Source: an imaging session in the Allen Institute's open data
# When a mouse sits still, a superficial set of inhibitory neurons in its visual cortex slowly comes on

Twenty-three minutes into an early training session, a mouse that had been catching nearly every change on its screen stopped responding. For the next 37 minutes it fidgeted, walked a little and sat still for minutes at a time, while the stimuli carried on. Throughout, 479 inhibitory neurons were being imaged in its primary visual cortex.

Quitting barely altered the first response of these neurons to the screen. The long rests that followed exposed a division among them. Most were more active during movement and quietened at rest. About one in six, commonest near the cortical surface, did the opposite, growing more active over tens of seconds of stillness. Inhibitory activity in the resting cortex therefore came from a different mix of cells, as well as being lower overall.

## The circuit and the experiment

Inhibitory neurons set when, and where on its surface, a cortical pyramidal cell can be excited. Other work has established several families. Parvalbumin basket cells inhibit cell bodies, somatostatin cells inhibit dendrites, and VIP cells mainly inhibit other inhibitory cells. Neurogliaform cells, common in layer 1, release a slow and diffuse inhibition.

In this three-month-old female, the calcium indicator jGCaMP8s was targeted to all inhibitory families at once. Eight planes, each 400 µm square, were imaged about 11 times a second at depths from 38 to 308 µm. They run from layer 1 to roughly the bottom of layer 2/3. Activity is given as ΔF/F, the percentage rise in a cell's fluorescence over its baseline. The molecular identity of the cells is unknown here, and there was no record of the pupil or gaze to consult.

The head-fixed mouse faced a stationary grating that stayed on the screen and occasionally turned by a right angle. There were four gratings, taken by the usual convention to be vertical (0° and 180°) or horizontal (90° and 270°). A lick within a second of a change earned water, and a premature lick restarted the trial.

While working, the mouse caught 66 of 68 changes, with a median delay of 0.36 s. It was also impulsive. It spoiled 246 of 334 trials by licking early, and licked at 7 of 14 sham changes. It showed more restraint in its last five minutes of work, then answered none of the remaining 214 changes, licked only five more times and let 21 free drops pass. A failed lick sensor is unlikely, because the twitch of the wheel that accompanied its answers vanished too. The mouse never really ran, advancing only about 5 m in the hour, so "movement" below means shuffling and slow walking.

## Four groups of cells, graded by depth

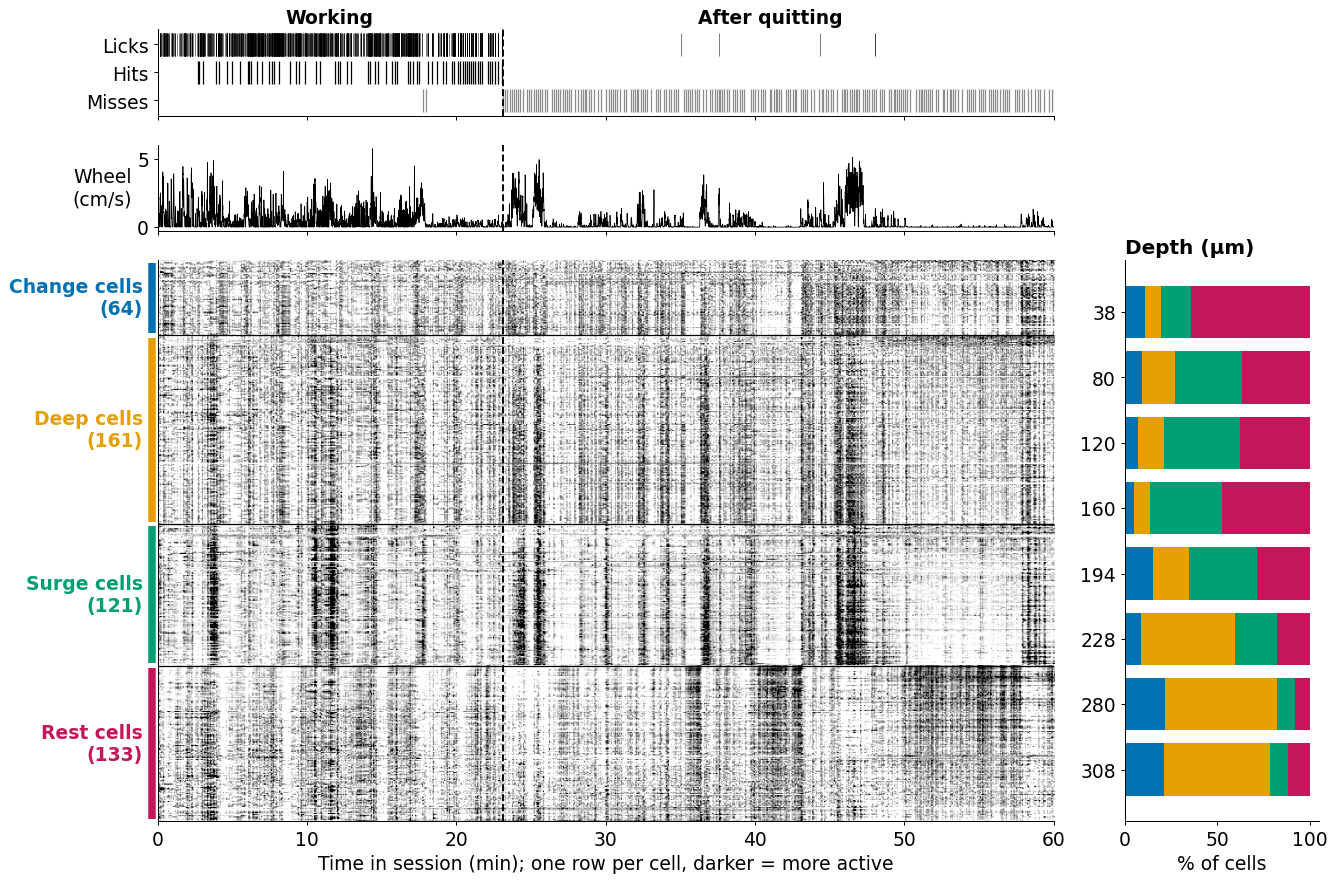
The figure shows the whole hour, with behaviour above and one row per cell below. By their shared fluctuations the cells fall into four groups, named here for what they do or where they lie.

The 64 change cells fired hard whenever the grating turned, and over half of them lay in the two deepest planes. The 161 deep cells followed both the screen and the body, and 78% lay below 200 µm. The 121 surge cells were quiet for long stretches and then erupted together; 71% lay between 80 and 194 µm. The 133 rest cells were the most superficial, and included 23 of the 36 cells in the top plane, in layer 1.

Membership was stable. Interleaved halves of the recording placed 95% of cells in the same group, against 29% by chance, and the working and idle periods agreed on 88%. Pairs within a group had mean correlations of 0.34 to 0.44, whereas pairs from different groups ranged from −0.02 to 0.30. The groups were intermingled within each plane, and distance mattered little. Partners less than 50 µm apart correlated at 0.45, and partners more than 200 µm apart at 0.42.

Roughly half of this shared activity had no measured cause. In the typical cell, the gratings predicted 3% of the variance in held-out stretches of the recording. Licking and wheel movement predicted 12%, or 19% with the preceding tens of seconds included, and screen and behaviour together reached 27%. The four group averages, taken from other planes, predicted 47%, well above the 26% achieved by a single population average.

Each group may share inputs and neuromodulator receptors, as members of a cell family would. The groups should not be equated with families, however. Deep cells shade into both rest cells and surge cells, and four is simply the finest repeatable division of a partly continuous population.

## Rest cells build up over tens of seconds of stillness

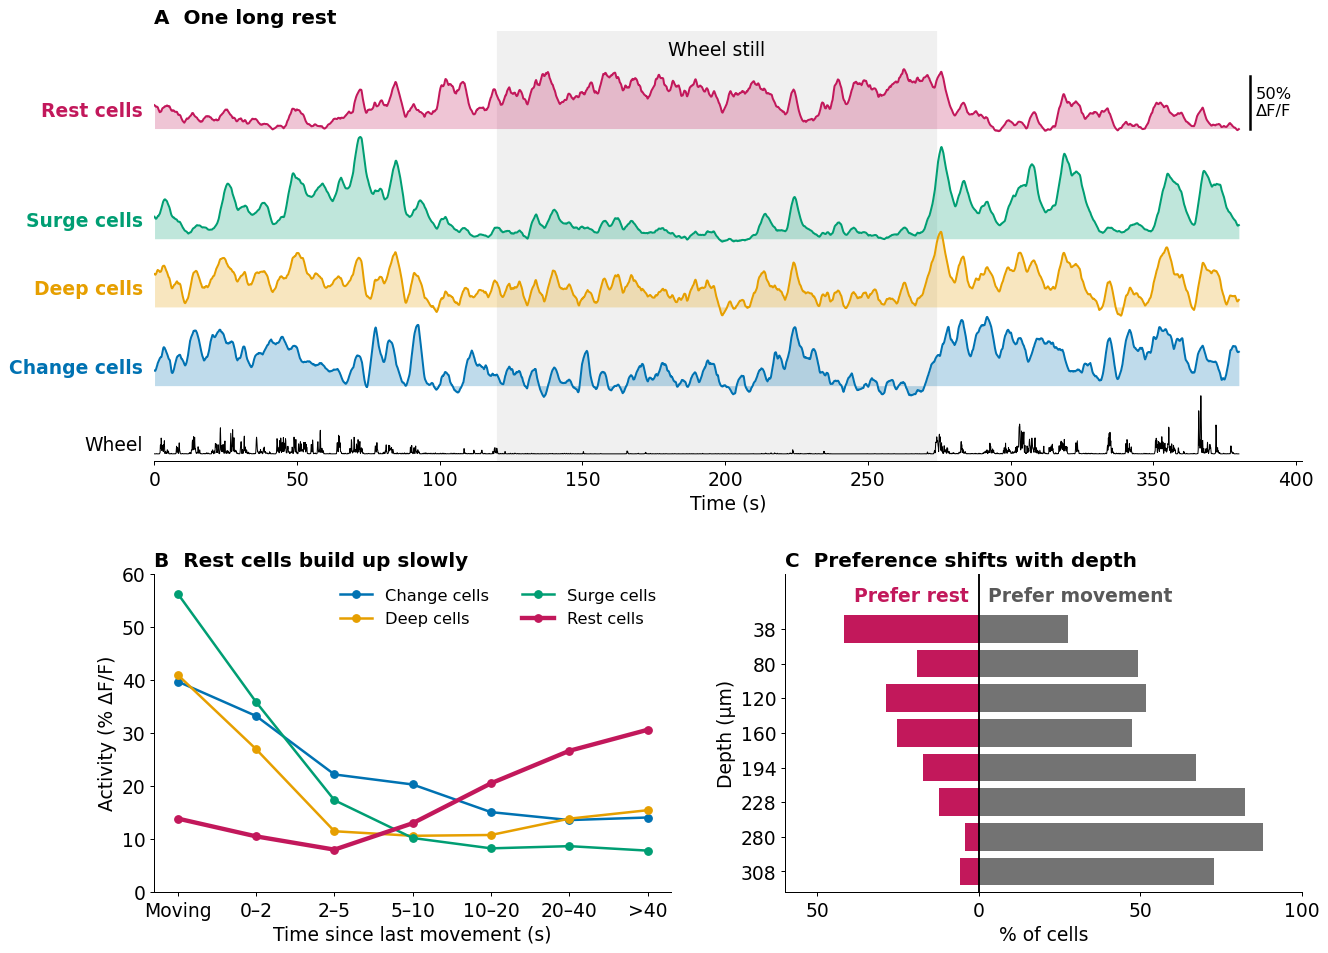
After the mouse quit, movement and long rest alternated without licking or drinking to confuse them. Compared with rest lasting more than 20 s, movement doubled mean activity, from 17% to 34% ΔF/F, and significantly raised it in 308 cells (64%). But 81 cells (17%) were significantly more active at rest, and all of them belonged to the rest group.

The balance shifted with depth (panel C). In the top plane, 15 of 36 cells preferred rest and 10 preferred movement. In the two deepest planes, only 8 of 162 preferred rest and 132 preferred movement.

Rest cells came on gradually (panel B). They averaged 14% ΔF/F during movement and sank to 8% between two and five seconds afterwards, when the other groups had also done most of their falling. They then climbed to about 20% at 10 to 20 s, and to 31% beyond 40 s. That last value comes from a few late rests, which also started higher; in panel A the climb begins while the movements are still dwindling. A climb appeared in 12 of 14 long rests, and activity fell again within nine seconds of the end of 12 of the 14.

Quitting itself did not turn these cells on. They averaged 15% while the mouse worked and only 10% over the next 12 minutes, and the earliest long rests barely raised them.

Drift does not explain the climb, since it reversed repeatedly and survived allowance for time in the session. In 63 of the 81 cells the preference for rest was visible even before correcting for the glow of surrounding tissue, which itself changed slightly in the opposite direction. Before any long rest had occurred, 78 of the 81 already fluctuated together.

They are not purely cells of idleness. They answered grating changes and licks with brief bursts, and reached their resting level for about a tenth of the working period. Something slow seems to raise and lower their excitability while their fast inputs remain.

Other work suggests what that might be. Bugeon and colleagues (2022, PMC9279161) found that the inhibitory subtypes of visual cortex that are most active in resting, oscillatory states express more inhibitory acetylcholine receptors. Those subtypes included basket cells, some somatostatin cells and one kind of neurogliaform cell, although as a whole they kept less of their axon in layer 1. My guess is that the rest cells are a mixture of such types, neurogliaform in layer 1, and that their slow climb reflects release from acetylcholine as arousal ebbs.

## Surge cells follow slow episodes of restlessness

Surge cells shared the upper layers with rest cells but behaved very differently. Their median level was 14% ΔF/F. On 36 occasions they rose together above 50% for more than three seconds, reaching a median peak of 83%. These surges typically lasted 7 s, the longest over 40 s, and together they filled about a tenth of the hour. The group's activity took about 17 s to lose most of its resemblance to its own past, against less than 2 s for change cells and deep cells.

The wheel moved more than four times as much during surges as outside them, although some surges came with little movement. A grating change raised the group by only 4% ΔF/F, yet the standing pattern mattered. Surge cells averaged 25% with horizontal bars and 17% with vertical ones, a gap that movement did not explain, and about three quarters of surges began on horizontal bars.

Surge cells also had the smallest cell bodies, about 12 µm across against 15 µm for deep cells, though the gap halved within a plane. Small size, a position in upper layer 2/3 and a weak response to a grating change suggest VIP cells. In other work, VIP cells are driven by locomotion and prefer weak stimuli (Millman and colleagues, 2020, PMC7591255). The surges would then be bouts of arousal, probably delivered by neuromodulators and adding to visual input.

One result fits less well. Most VIP cells have been reported to respond to reward and punishment early in learning (Szadai and colleagues, 2022, PMC9683790). Surge cells showed no extra response to water, rising by 6.9% ΔF/F after rewarded licks and 8.5% after premature ones, although those carried a mild penalty.

## Change cells kept reporting changes that the mouse ignored

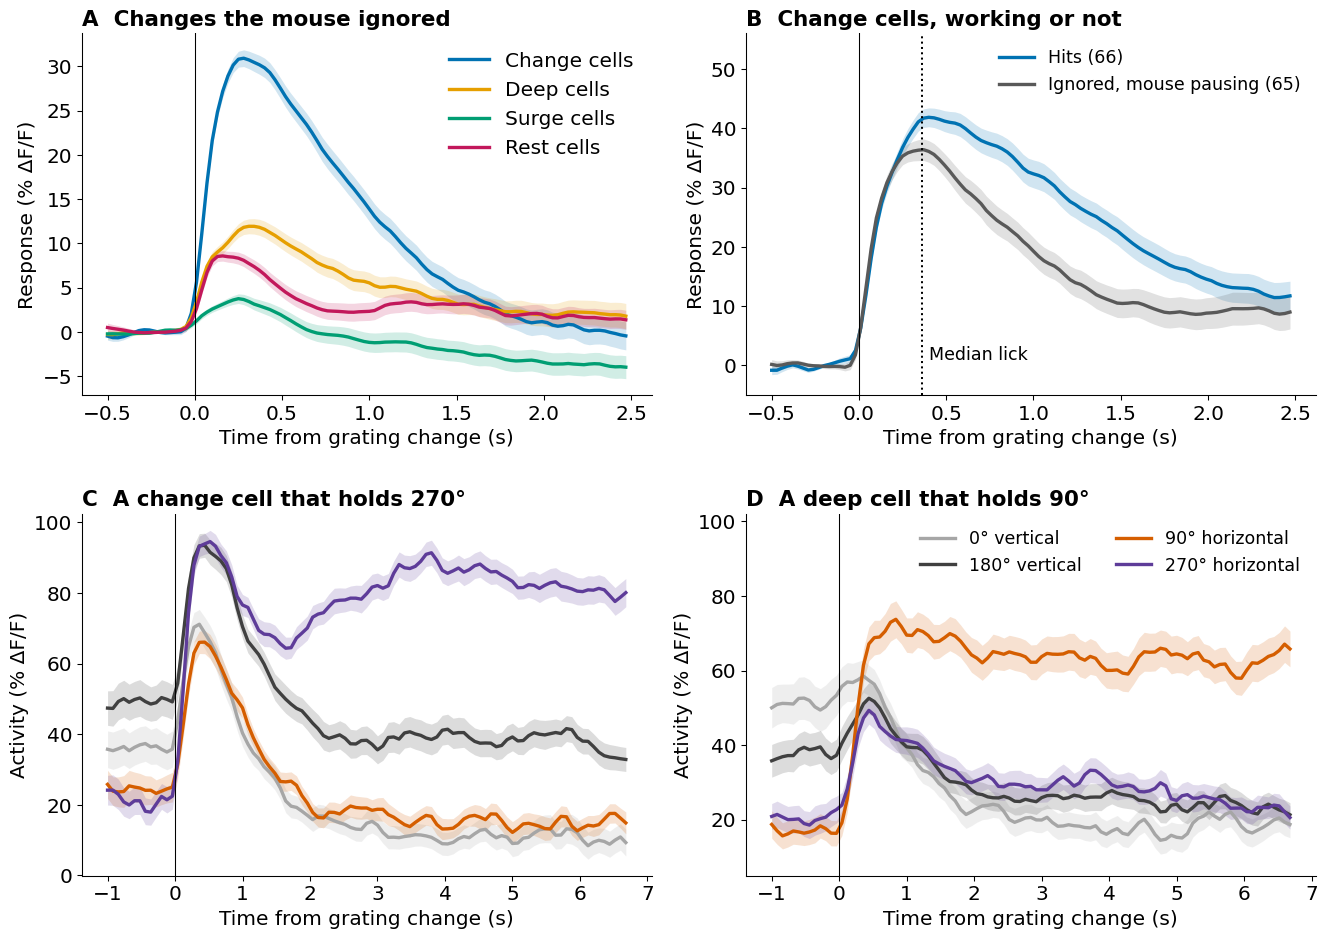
A turn of the grating excited 388 cells (81%) and suppressed 17. The excited share grew from 56% in the top plane to over 90% in the deepest planes, as expected nearer the layer that receives most thalamic input. Change cells responded most by a wide margin (panel A; shading shows standard errors). They began to rise within a tenth of a second, peaked at 31% ΔF/F after 0.3 s, and had fallen halfway by one second. Of the 64, 58 responded to all four gratings.

This burst did not depend on the mouse answering. The group's activity rose on 234 of the 235 changes shown after the mouse quit. Partway up the rise, before 0.2 s, its response averaged 25% ΔF/F on hits and 23% on ignored changes. Because a working mouse holds still before a change, the fairest comparison is with ignored changes that fell in a short pause between movements. Those gave 27%, indistinguishable from hits (panel B). The population pattern that signalled orientation in the first half-second during work still identified it on 96% of the changes after quitting.

Hits did pull ahead later, reaching 38% against about 28% between 0.4 and 1 s, when the mouse was already licking. Across cells, this extra activity resembled the pattern seen with unrewarded licks (correlation 0.63) more than the visual response (0.26). Only rest cells hinted at an earlier advantage on hits, 10% against 7%, and that difference was marginal.

The first volley thus looks like a feedforward visual signal that arrives whether or not it will be used. The mouse's failure to respond probably arose beyond this circuit, although the excitatory cells that carry its output were not observed.

## A stationary grating stays represented for many seconds

The burst faded, but the cells kept signalling the grating that remained on the screen. Between 3 and 6.5 s after a change, with movement taken into account, 209 cells were more active for horizontal gratings and 47 for vertical ones.

More surprisingly, 269 cells (56%) distinguished the two horizontal gratings from each other, 141 preferring 90° and 128 preferring 270°. These gratings have the same orientation and should differ only in where their light and dark bars fall. Panels C and D of the figure above show two strong examples. The first bursts for every grating, dips, and then recovers to a high plateau for 270° alone. The second holds a plateau for 90°. Preferences were consistent between the early and late parts of the session (correlation 0.86), and opposite preferences were intermingled, which argues against stray light from the screen.

The population identified which of the four gratings was present on 92% of held-out trials six seconds after a change, where chance is 25%. It did equally well at 15 s, on the 49 occasions when a grating lasted that long.

Inhibitory cells are often described as broadly tuned because they pool many neighbours. Here the pooling apparently did not erase the position of the bars. A plausible mechanism is that each cell receives an unequal share of sustained input from pathways signalling light and dark at its spot in the visual field.

Only 63 cells (13%) distinguished the two vertical gratings. Head-fixed mice move their eyes mainly sideways (Meyer and colleagues, 2020, PMC7284311), which would shift vertical bars on the retina and leave horizontal bars in place. That could explain the asymmetry, but so could the chance placement of the bars over this patch of cortex. The vertical pair was only slightly easier to tell apart at rest than around movements (95% against 86%, not significant).

## Nearly every cell joins a wave that starts before a premature lick

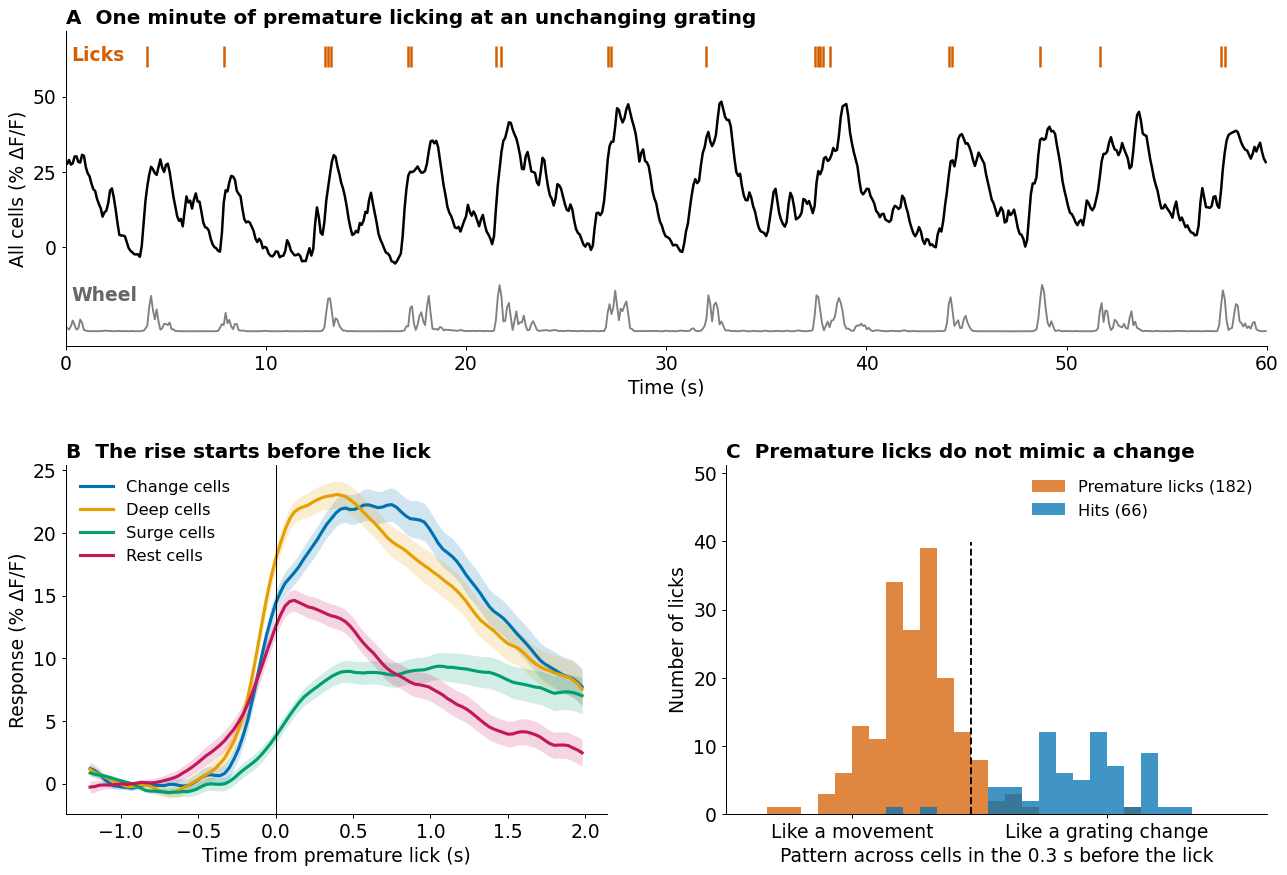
The mouse's impulsiveness supplied 182 isolated licking bouts at an unchanging grating, typically after a pause of 3.6 s. These came with a wave of inhibitory activity (panel A) that recruited 447 cells, or 93%. Over half a second the population rose by 16% ΔF/F, against 10% for an ignored grating change. Licks started from a lull, however, and both events brought activity to a similar level. The animal's own action engaged these visual cortical neurons at least as strongly as the event it was meant to detect.

The wave began before the tongue reached the spout (panel B). Rest cells crept up first, reaching a fifth of their peak about 0.35 s before contact. All four groups then turned sharply upward together, about a quarter of a second before contact, ahead of the wheel at about 0.1 s. Surge cells climbed most slowly but did not clearly start later.

Was the mouse licking because its cortex had produced a false change signal? Probably not. After quitting, real changes and spontaneous movements evoked distinguishable patterns across the cells. Judged against those two patterns, the 0.3 s before a hit looked like a grating change in 64 of 66 cases. The same interval before a premature lick did so in only 15 of 182 (panel C), although other ways of comparing the patterns raise that share as far as a half. Change cells, which dominate the response to a real change, rose less than deep cells before these licks. Nor did any group's activity just before a change predict how quickly the mouse would answer.

The wave is more probably a broadcast of the coming action from motor or arousal systems. Its lead is short, and unrecorded movements of the face could have begun earlier, so it need not represent a decision.

## Part of the movement response may be visual

One detail hints at two sources for that wave. Change cells responded almost twice as strongly to a premature lick when the bars were vertical as when they were horizontal, 24% against 13% ΔF/F. The same held for 57 lick-free movements after the mouse quit, 25% against 11%. The difference survived allowance for the cells' starting level and for the vigour of the movement. Deep cells rose about equally with either orientation, by 23% and 21% at licks.

Sideways eye movements would produce this pattern. In head-fixed mice they accompany attempted head turns (Meyer and colleagues, 2020). They would sweep vertical bars across the retina, creating a real visual change, while merely sliding along horizontal ones. On this reading, change cells are partly seeing the consequences of the mouse's movement, whereas deep cells receive a signal about the movement itself. Without a record of gaze this remains a hypothesis, but it predicts that the difference should disappear on movements in which the eyes stay still.

## What this session adds

In this one mouse, inhibition in upper visual cortex ran on several clocks. Change cells marked visual events within a fraction of a second, nearly all cells marked actions, surge cells followed restless episodes lasting seconds to a minute, and rest cells built up over tens of seconds of stillness. Beneath all of these, the cells held a steady record of the pattern on the screen.

Movement-related activity in inhibitory cells is well known (Pakan and colleagues, 2016, PMC5030095). The slow, superficial rise at rest is easier to miss, because it needs an animal that stays still for a long time, and this mouse almost never paused for 20 s while it was working. Whether the four groups match molecular families, and whether they change as the mouse learns, cannot be settled from a single session.

